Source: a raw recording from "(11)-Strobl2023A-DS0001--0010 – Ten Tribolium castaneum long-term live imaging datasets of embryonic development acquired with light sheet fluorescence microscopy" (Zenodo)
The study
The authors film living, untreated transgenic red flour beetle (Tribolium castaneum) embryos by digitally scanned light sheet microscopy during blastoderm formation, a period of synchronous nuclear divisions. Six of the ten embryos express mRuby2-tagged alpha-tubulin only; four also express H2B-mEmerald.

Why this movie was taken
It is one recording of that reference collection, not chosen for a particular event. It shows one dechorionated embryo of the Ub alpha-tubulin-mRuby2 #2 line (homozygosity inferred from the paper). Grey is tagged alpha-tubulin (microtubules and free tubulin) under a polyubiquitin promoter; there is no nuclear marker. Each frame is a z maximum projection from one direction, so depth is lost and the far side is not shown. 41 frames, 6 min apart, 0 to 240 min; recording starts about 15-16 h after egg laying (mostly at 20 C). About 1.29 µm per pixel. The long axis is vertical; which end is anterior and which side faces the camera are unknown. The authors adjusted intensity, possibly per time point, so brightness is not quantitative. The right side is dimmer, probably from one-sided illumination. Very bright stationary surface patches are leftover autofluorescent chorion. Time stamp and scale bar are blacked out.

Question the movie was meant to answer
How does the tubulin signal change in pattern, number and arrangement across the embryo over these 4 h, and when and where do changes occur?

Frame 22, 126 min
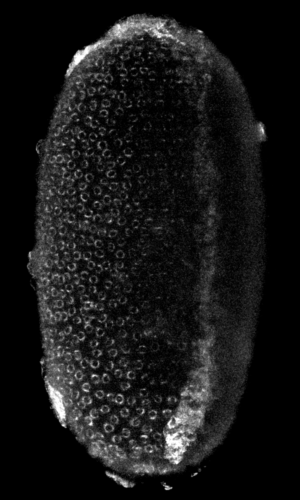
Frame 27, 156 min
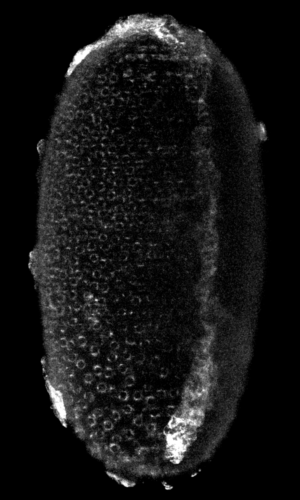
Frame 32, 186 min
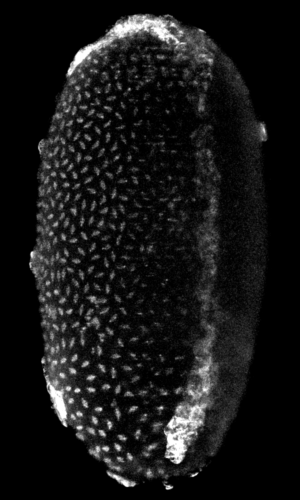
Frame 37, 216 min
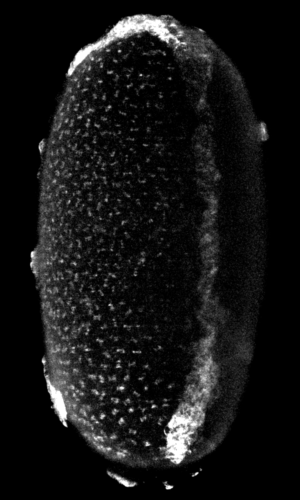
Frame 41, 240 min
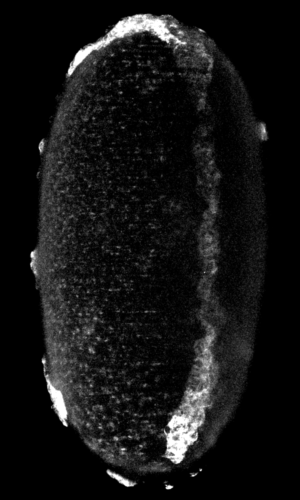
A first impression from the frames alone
A mitotic wave appears in the third division and may follow local nuclear spacing. Seen: at 180 min energids at the sparse lower pole and on the flank are compact two-ended bodies, while those further inward and toward the upper pole are still hollow rings. At 198 min the lower ones have split while many upper ones remain whole rods. The first two mitoses show no comparable lag at 6 min sampling, and the spindle-to-spindle interval lengthens from about 66 to 96 min. Established: density-dependent cycle slowing is known in other insect syncytia. Inference: the most open region leads and crowded regions trail, as a local nuclear-to-cytoplasmic control would predict. The lit flank also leads, so illumination or edge-on viewing is a competing explanation there.

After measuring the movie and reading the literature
Final beetle division wave starts in different places
In three of four filmed beetle embryos the last recorded round of nuclear division crossed the visible egg surface as a wave, starting in a different place each time, and nuclear crowding did not consistently predict which region divided first.

First, what failed or could not be run. My own preferred mechanism, that a small phase offset is carried from one division to the next, was not significant in any of four embryos once tested along the axis against a shift null. Orientation is unknown and only the lit part of one side is visible, so a fixed territorial pattern cannot be excluded. Density was not manipulated.

Beetle nuclei divide in near-synchrony in a shared cytoplasm. The first reader saw that the third division here (the authors' 12th) is not simultaneous, and suggested that uncrowded nuclei go first.

The lag is real. At 180 min the lower pole and left flank hold compact forming spindles while the upper pole still has hollow rings. A within-object shape ratio is 0.99 at the bottom and about 0.55 at the top, and near-uniform one frame later. Spindle onset differs by about 7 min, mostly because the top row is late. The lag in splitting at 198 min is visible by eye but my measurements did not resolve it.

Two details fail. The second division already runs in the same order, by 4-5 min. And the late upper pole is not the most crowded region; the middle is.

Three sister embryos were checked. DS0003 has a wave of about 30 min, poles first. DS0001 has one of about 19 min, middle first. DS0005 has little. So 3 of 4 embryos show a clear wave, with three different visible origins. Projection and 6 min sampling limit DS0004, where the lag is about one frame, but cannot create 19-30 min lags seen as shape changes. Display scaling is common to a whole frame. Shared one-sided lighting could exaggerate DS0004's flank lead, not the axial waves.

Does crowding set the order? In DS0004 some evidence favours it: spindle shape at 180 min correlates with spacing (rho 0.25, p 0.006), but only 0.09 (p 0.17) after removing position, and onset time gives 0.02. In the other three, onset against spacing is -0.14, +0.46 and +0.19, where negative is required; none is significant. Sparse-first is thus reproduced in 0 of 3. I call the density rule not supported, though a contribution in DS0004 is possible.

Seen: regional timing, different origins, and intervals lengthening from 67-71 to 99-121 min. Untested: cause.

The source paper names 'synchronous division waves' without origin or direction in the passages read. Pole-first waves are established in Drosophila and density-linked cycles in a cricket. What is left is differing origin in a beetle, from three embryos. Chromatin-labelled, four-view imaging at under 1 min would test it.

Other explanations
1. Local nuclear spacing (first reader). For, in DS0004 only: lower pole sparsest (26.2 µm) and first; frame 31 shape correlates with spacing (rho 0.25, shift p 0.006; 0.22, p 0.004 away from the poles) and frame 15 too (0.42, shift p 0.009). In DS0003 the sparser poles lead. Against: in DS0004 it falls to 0.09 (p 0.17) in M3 and 0.22 (p 0.09) in M2 once axial and lateral position are removed, and contrast onset shows none (0.02, p 0.96). Elsewhere onset vs spacing should be negative and is -0.14 (p 0.29), +0.46 (p 0.06), +0.19 (p 0.16); mid-embryo 0.18, 0.15, 0.04. Interval vs spacing at the preceding division: 0.08, -0.09, 0.29, -0.04; vs spacing at M3, +0.45, -0.25, +0.71, +0.49, three with the wrong sign. Shape vs spacing in the others is -0.13 to 0.04. General rule 0.12; a contribution in DS0004 0.3.
2. Illumination or edge-on viewing. For: bright left flank leads in DS0004 (lateral rho 0.59, M2 0.67) and mildly in DS0005 (0.31). Against: -0.06 in DS0001 and 0.10 in DS0003 under the same lighting. Flank lead in DS0004 0.35; axial waves 0.05.
3. Fixed territory (for example future serosa or dorsoventral) viewed from different sides. Poles-first and middle-first cannot be reconciled by flipping the axis, but rotation about it could. Untestable, orientation unknown. 0.25.
4. Temperature, handling or chorion patches. DS0004's late top adjoins chorion, but so does its early lower pole; DS0001 has no large patch and a strong wave. 0.1.
5. Display rescaling: common factor per frame, cannot order regions. 0.02.

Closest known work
Nearest: PMC3616919 (opened; Drosophila): mid-embryo nuclei have slightly longer cycles, giving mitotic waves from both poles. Same: regional timing, poles-first as in DS0003. Differs: DS0001 is middle-first and DS0004 lower-pole-and-flank-first.
PMC3813724 (opened; Drosophila): wavefronts from near both poles, slower in later cycles. Same relation and difference.
PMC9259616 (opened; cricket): cycle duration rises with local density as synchrony declines. Same: longer cycles, less synchrony. Differs: density did not consistently predict timing here.
PMC12705995 (opened; Tribolium): names the 12th synchronous division wave and one atypical pattern; no spatial timing in passages read.
PMC10602009 (opened): source, as above.
PMC6047830 (opened): nothing on division timing in passages read.
PMC6027435 (not opened): cites Cdk1-wave papers.
Left as new: a different visible origin in each of three Tribolium embryos.

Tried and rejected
Phase carry-over from division 2 to 3: dropped as a claim after shift nulls. M1 to M2 carry-over is also inconsistent (0.28, 0.15, -0.36, 0.27). Contrast fall time as an anaphase marker: late, mixes daughter asters. Shape index for frame 34 anaphase: no trend though the eye sees one. Shape index in frame 14: erratic from drift. Shape index in DS0003 frame 33, DS0001 frame 31 and DS0005: noisy. Sparse-first by curvature-corrected spacing, M2 spacing, intervals, partials, pole exclusion and shift nulls. DS0001's tile rho of 0.63 drops to 0.15 per energid away from the poles, so reverse density dependence is not claimed either. Syntax failure. DS0006 unavailable. Searches: checks.

